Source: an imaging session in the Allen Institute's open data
# A motor cortex neuron that drives a water spout bursts as licking starts and falls quiet as it continues

For nearly twelve minutes, one neuron in a mouse's motor cortex controlled a water spout. The more active the cell, the faster the spout approached. The mouse collected 67 rewards in a row while the task was made progressively harder, which looks like a neuron being trained to fire more. Yet the cell had burst twice as often beforehand, at rest, and after an early slump and recovery it added no bursts as the difficulty rose.

What the cell had was a particular place in the animal's behaviour. It often burst at the start of a bout of licking and was almost silent for the remainder. It also often burst about a tenth of a second after the spout began to pull away. About twenty other cells joined it on both occasions. The interface, though wired to a single neuron, appears to have been listening to a group that marks the beginning of an action.

## The circuit and the task

Layer 2/3 of motor cortex combines sensory input with signals from the thalamus and other cortical areas, and passes the result to the deeper layers that address the brainstem and spinal cord. A brain–computer interface gives one of its cells, the conditioned neuron, a direct effect on the world. In published experiments with this type of task, the conditioned neuron roughly doubled its response within 40 trials while most neighbours changed little (Daie and colleagues, 2026, bioRxiv preprint).

Here, 749 putative cells were imaged 58 times a second, 122 micrometres deep in the primary motor cortex of a nine-month-old, water-restricted female mouse. They carried the calcium indicator XCaMP-G, which brightens when a cell fires. The records do not establish the cell type or the animal's earlier training. A "burst" below means a brightening of at least 70% within a tenth of a second. The conditioned neuron's typical burst was about 190%, and isolated bursts faded by half in 0.22 seconds.

Each trial began with a tone. The neuron then had ten seconds to move the spout 7 millimetres, after which a lick released water. The spout stayed for at least three seconds, withdrew once the neuron was quiet, and the next tone followed about 0.75 seconds later. The gain, meaning spout speed per unit of brightness, was lowered in three planned cuts to about a third of its starting value. It also changed in ways the saved settings do not record, probably through a fault. It slid steeply over the first eleven trials before recovering, wavered until trial 34, and collapsed during trial 68 of 72. A 103-second rest recording and an abandoned five-trial run preceded the task. All measurements below come from this one session.

## Success did not require more firing than at rest

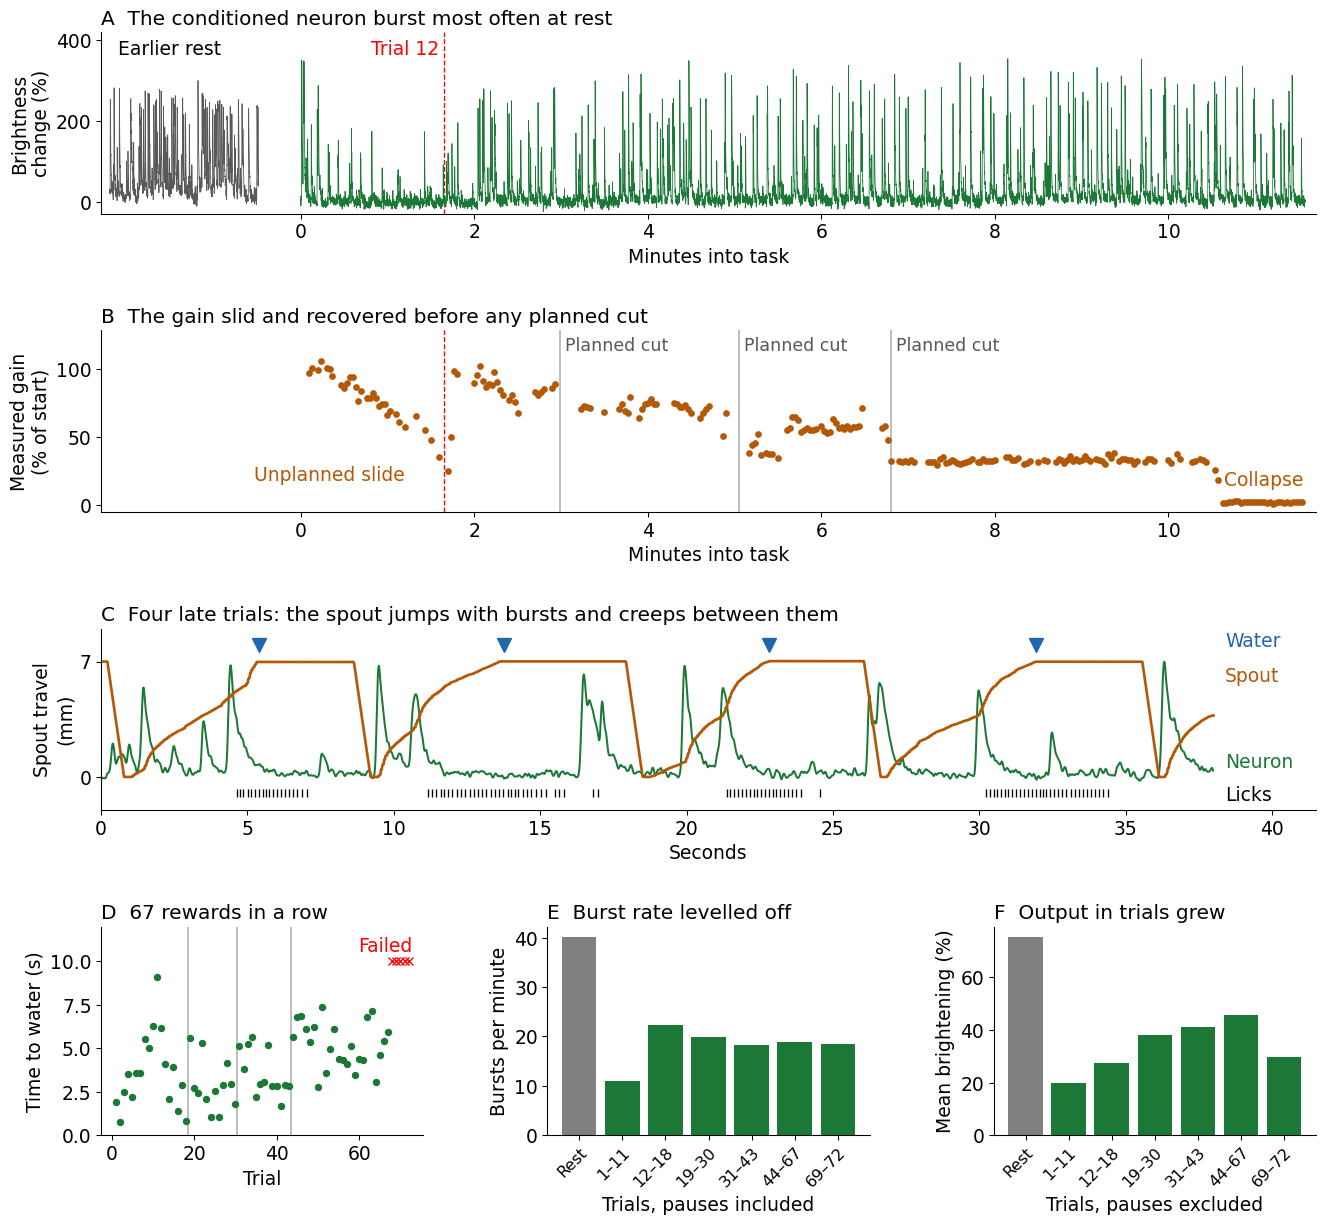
The conditioned neuron burst 40 times a minute at rest and 18 times a minute during the task. It ran against its neighbourhood in this: of 190 cells with frequent calcium events, 150 were more active in the task. Across the three planned cuts its rate was flat, at about 19 bursts a minute after each. The spout took longer, a median of 5.2 seconds at the hardest setting against 2.6 and 2.9 at the previous two.

Its output within trials did grow. Average brightening doubled from 22% in the first 18 trials to 45% at the hardest setting, still well short of the 75% at rest. Most of that rise came by trial 30. Only 14 cells gained more, although one in five did when each is judged against its own variability, so the rise is uncertain evidence of selective learning.

The unbroken run of rewards owed much to the apparatus. The brightness at which the spout began to move lay below the cell's baseline, so the spout crept forward between bursts. Creep supplied about half of the travel, and six trials were won without a burst. Even at the hardest setting, creep alone would have covered the distance in about 9.6 seconds, just inside the limit. That margin depended on the baseline having drifted up by about 5%. At its early level, creep would have needed about 12 seconds.

Timing did contribute. In a simulation that closely reproduced the late trials, the neuron's real activity delivered the spout in 5.1 seconds on average, against 5.8 seconds when the same activity was shifted in time relative to the tones. But its resting activity, replayed through the same rule, did better than either, at 4.1 seconds.

There was thus little pressure on the circuit to raise this cell's output further, which may explain why the planned cuts drew no extra bursts. Its resting rate, the highest in the field, may partly reflect selection, since experimenters favour active cells for this task.

## The neuron marks the start of licking

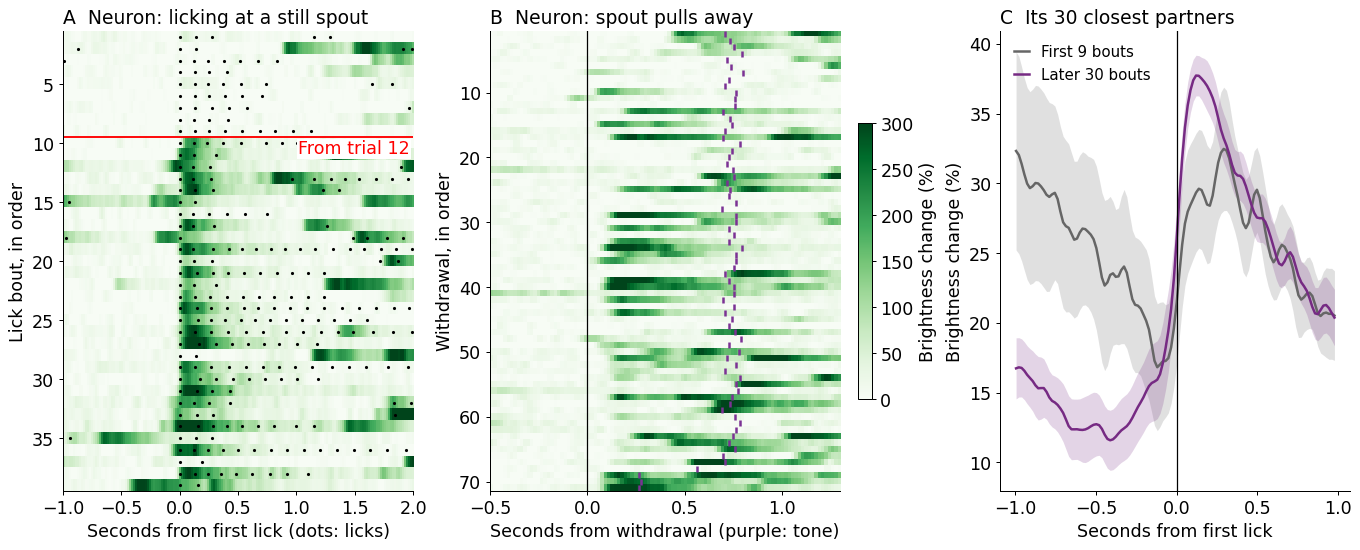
The clearest view of the neuron's own preference comes from the pauses after reward, mostly in the first 27 trials, when the spout stood still at the mouth and the mouse sometimes began licking again. Of 39 such bouts, 25 opened with a burst, where chance predicts about six. The average signal began to climb roughly 35 milliseconds, or two images, before the tongue touched and was halfway up at contact. These bursts could neither move the spout nor earn water.

Once licking was under way, at seven licks a second, the neuron nearly stopped. From 0.4 seconds into a bout until its end, it burst 4 times a minute, against 25 at other times. Drinking cannot account for this, because the contrast was sharper still before water arrived: one burst in 72 seconds of continued licking, against 30 a minute during the remainder of the trials. Nor was the cell merely recovering, since bouts that opened without a burst were just as quiet. The neuron was therefore silent on many final approaches, when firing would have brought the reward sooner.

During trials, a burst came just before the first lick on 39 of 67 occasions. That link is less telling, since a burst itself pushes the spout within reach of the tongue.

The cell probably receives a brief excitatory signal when the animal passes from stillness to movement, followed by inhibition or a loss of drive. Its rise comes so close to tongue contact that it more likely accompanies the movement than commands it. Other work shows that the start of a lick bout is a distinct neural event, for example in the cerebellum (Gaffield, Sauerbrei and Christie, 2022, eLife). Here the relevant movement could equally be of the jaw, whiskers or a forelimb, which were not measured.

## The link to licking appeared after the spout nearly stalled

The neuron did not behave this way throughout. None of the first nine bouts at the still spout opened with a burst. From trial 12 onward, 25 of 30 did. The overall burst rate doubled at the same point, about 100 seconds into the task, from 11 a minute in the first eleven trials to 22 in the next seven.

This was also the low point of the unrecorded slide in gain. By trial 11 the gain was down to about 40%, and that trial lasted 9.1 seconds, the slowest success of the session. At full gain the same activity would have needed under four. Early in trial 12 the gain fell to about a quarter. It then returned to full strength just as the neuron burst and the mouse began to lick, and the spout covered its last three millimetres in a second.

The licking itself looked much the same. Bouts lasted a median of 0.6 seconds both before and after. Later bouts tended to follow longer breaks, but even among those with breaks as short as the early ones, 12 of 17 carried a burst.

The pauses after reward also lengthened, to a median of 6.1 seconds in trials 12 to 27 from 3.7, and later shrank to 3.2. Bursts need not have caused this. At the restored gain, the cell's baseline alone could keep it from counting as quiet for several seconds, and lower gains made that requirement easier to meet.

One guess is that the failing spout led the mouse to adopt a movement that recruits this cell, and that the sudden return of control rewarded it. Against that reading, the neuron was already vigorous at rest, in the first two trials and in the abandoned run, where it burst about 20 times a minute. The dividing line was also chosen after seeing the data. The change may be recovery from a temporary suppression during the first easy rewards. Nothing here requires synaptic plasticity.

## The departing spout triggers the cell, and the tone does not

The official start signal had no clear effect on the conditioned neuron. A burst followed within 0.3 seconds of 10 of the 72 tones, close to the chance level of 9%. This may be by design, since the published experiments chose cells with weak responses at trial start. The withdrawal of the spout was far more effective. It drew a burst on 25 of 71 occasions, with a median delay of 122 milliseconds, and the middle half of those delays fell between 101 and 135 milliseconds. No other cell responded as strongly to withdrawal relative to its own variability.

The response depended on what the mouse was doing. None of the 19 withdrawals that interrupted licking drew a burst, whereas 25 of the other 52 did.

These bursts arrived about 0.6 seconds before the spout was allowed to advance, so much of their signal had faded before it could be used. Twenty of the 25 came with no lick contact. They also occurred on three late withdrawals when the spout was far out of reach and moved back only about a millimetre. Loss of contact with the tongue is therefore not needed.

Withdrawal did dim the typical cell by under 2% for an instant, probably through a small jolt of the brain. The neuron's burst was over a hundred times larger, opposite in sign, and dozens of times larger than the change in the surrounding tissue.

The likely trigger is the sound, vibration or whisker stimulation made by the moving spout, which in the published apparatus carries a pole for the whiskers to feel. The fixed delay and hit-or-miss character would fit a quick movement that the mouse makes on some withdrawals only. That would give the two kinds of burst a common cause, though a sensory response that is shut off during licking remains possible. Together, lick onsets and withdrawals coincided with just under half of the neuron's bursts in the task. The remainder, like those at rest, had no measured trigger.

## One group of cells shares both responses

Besides the conditioned neuron, 68 cells brightened at the start of licking at the still spout, and 41 brightened at withdrawal. Twenty-one did both, where independent responses would give about four, and most of these faded as licking went on. Cells also succeeded or failed together. The neuron's 30 closest partners, identified from separate bursts in mid-trial, brightened by 21% at withdrawals on which it burst and by 2% at the others. Unlike the neuron, however, most of these partners stayed active during continued licking.

This coordination stands out in a field where cells were only weakly correlated. The average correlation between two cells was 0.03, and the strongest shared pattern carried only 7% of the variance. Nevertheless, five well-chosen cells predicted 48% of the variance in the conditioned neuron's activity in held-out stretches, and all the cells together predicted 58%. Without six faint signals that might have been pieces of the neuron itself, the rest still predicted 49%.

Much of this arrangement predated the day's task. Cells whose rapid changes followed the conditioned neuron at rest tended to be those that followed it during the task, with a correlation of 0.59 across cells. There were exceptions, including its strongest task partner, which was almost unrelated to it at rest.

The partners also shed light on the change at trial 12. In the first nine bouts they were still active from earlier behaviour, and went only from 25% above baseline to 29%, with a dip between. In later bouts they started from quiet and jumped from 12% to 36%. The conditioned neuron may burst only when the group makes a sharp start from a low level. Common input is the simplest explanation for the grouping, perhaps reinforced by local excitation. Correlations cannot separate the two.

## Licking engages the wider circuit far more than water does

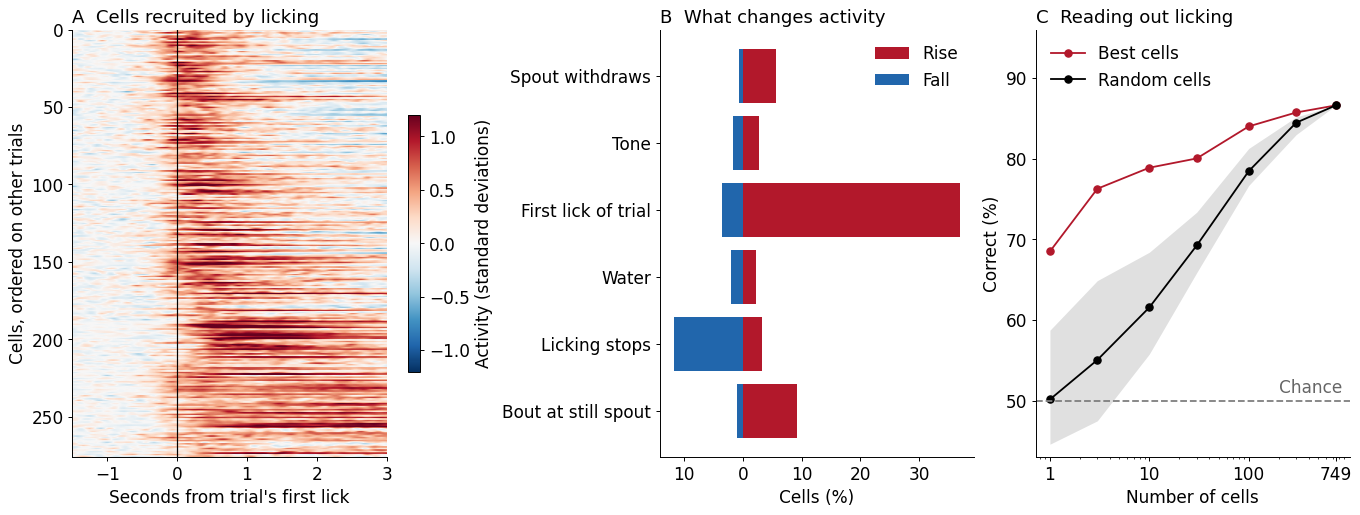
On 65 of the 67 rewarded trials the mouse was licking before the spout arrived, and the first lick led the water by a median of one second. Around that first lick, 276 cells (37%) brightened and 26 dimmed, judged against time-shifted activity. Many changes were small: only 112 cells rose by more than 10%. The spout's approach and the expectation of water probably contribute, since just 9% of cells responded detectably to the fewer and shorter bouts at a still spout.

The recruited cells peaked a median of 0.45 seconds after first contact. In long bouts, half or more had lost at least half of their response after two to three seconds, while the others stayed active. When licking stopped, 88 cells dimmed and 24 brightened, so the end of a bout was mainly a loss of activity. The tone excited 21 cells. Water excited 17, on the 26 trials where licking began early enough to separate the two. That smaller sample could miss weak responses, but on such trials the first lick still excited about five times as many cells.

Whether the mouse was licking in a given fifth of a second could be read from the whole population with 87% accuracy on held-out data, where chance is 50%. Accuracy was 84% when the spout was at or near the end of its travel, so spout position does not explain it. The ten best cells gave 79%, about the same as 100 random ones. The conditioned neuron alone gave 55%, as expected of a cell that reports only the start.

The diffuse glow of axons and dendrites around the cells also gave 82%, and some of that may be brain movement. Still, 222 of the cells brightened at the first lick when that glow was subtracted in full. Movement signals are known to be widespread in the mouse brain (Wang and colleagues, 2025, Nature Neuroscience). This patch of cortex probably receives a broad movement-related drive, which some cells follow briefly and others for as long as the action lasts.

## When control was lost, the bursts continued

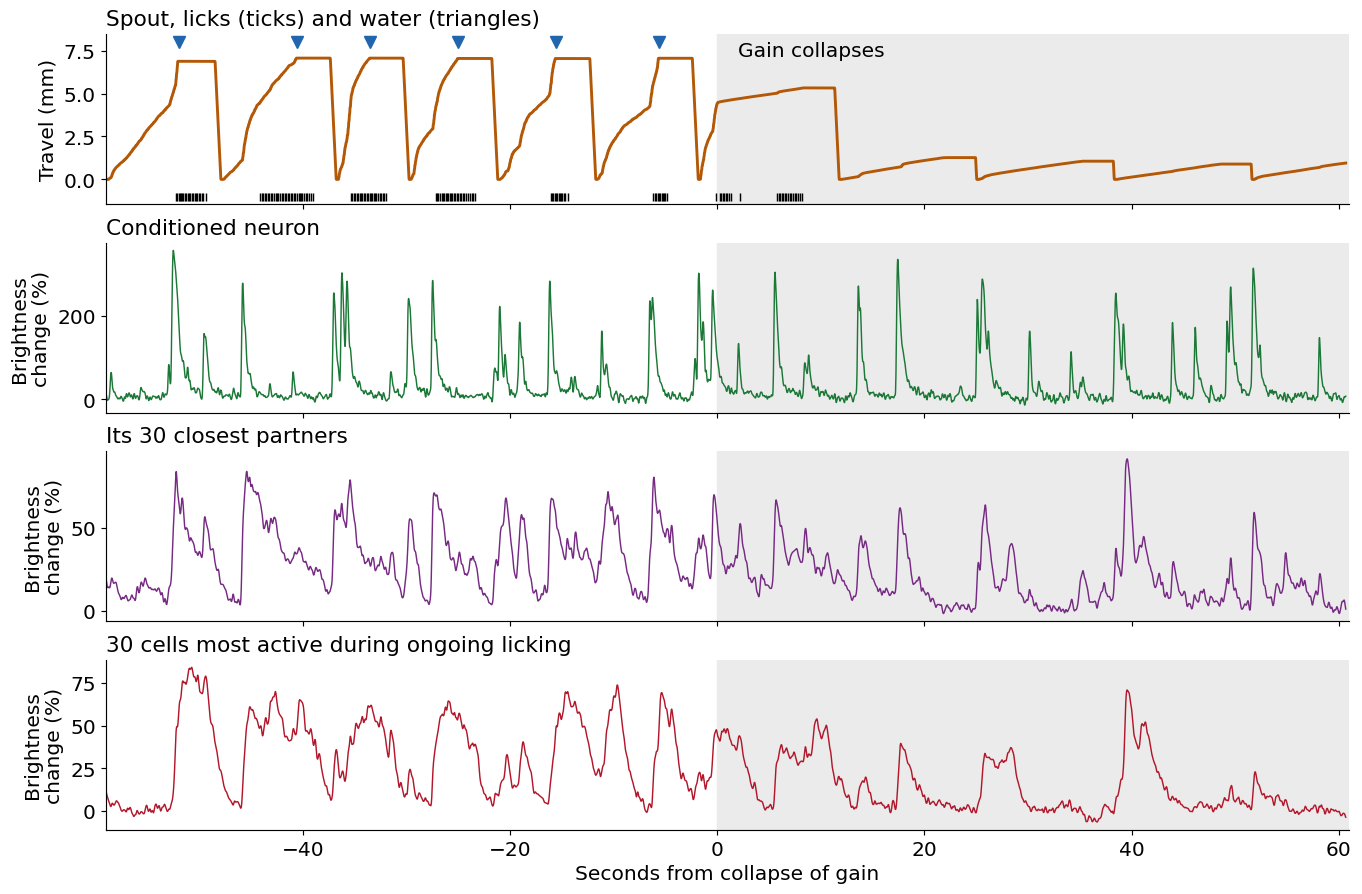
Partway through trial 68, the drive that a burst delivered to the spout fell more than tenfold. In the four remaining trials the spout advanced only about a millimetre, the tongue never touched it, and no more water came.

The conditioned neuron neither escalated nor stopped. It burst 18 times a minute in those trials and their pauses, against 19 before, and its bursts kept their size. Within the trials proper there was some decline, from 21 to 15 bursts a minute, and from 45% to 30% in average brightening.

The cells around it changed more. Thirty that had been most active during ongoing licking fell from 28% to 12% in average brightening during trials, and 28 of them declined. They showed occasional surges, which may have been licks at empty air that the spout could not register. The neuron's own partners faded just as much, from 29% to 10%, with all 30 declining. They still rose with each of its bursts, at about three quarters of their former strength.

Over this one minute, then, the bursts did not depend on the spout arriving, on reward, or on sustained activity in the partners. A plausible guess is that they reflect attempts to act, while the lasting activity in both sets of cells needs the action to be carried through. They could also be the same spontaneous bursting seen at rest, and four trials cannot tell the two apart.

## What this suggests about the circuit

In this mouse, some cells in upper motor cortex marked the start of licking while others followed its continuation, and the conditioned neuron was a sharp example of the first kind. Its timing followed the animal's behaviour more visibly than the reward rule. It fired when firing was useless and fell quiet when firing would have helped. Its output rose after an early slump but never regained its resting level, and three planned cuts in gain drew no extra bursts. This does not contradict reports of selective learning, since the task here could be passed with very little. It does suggest that what a single neuron can do for an interface depends on the group it already belongs to, and on the movements that call that group into action.

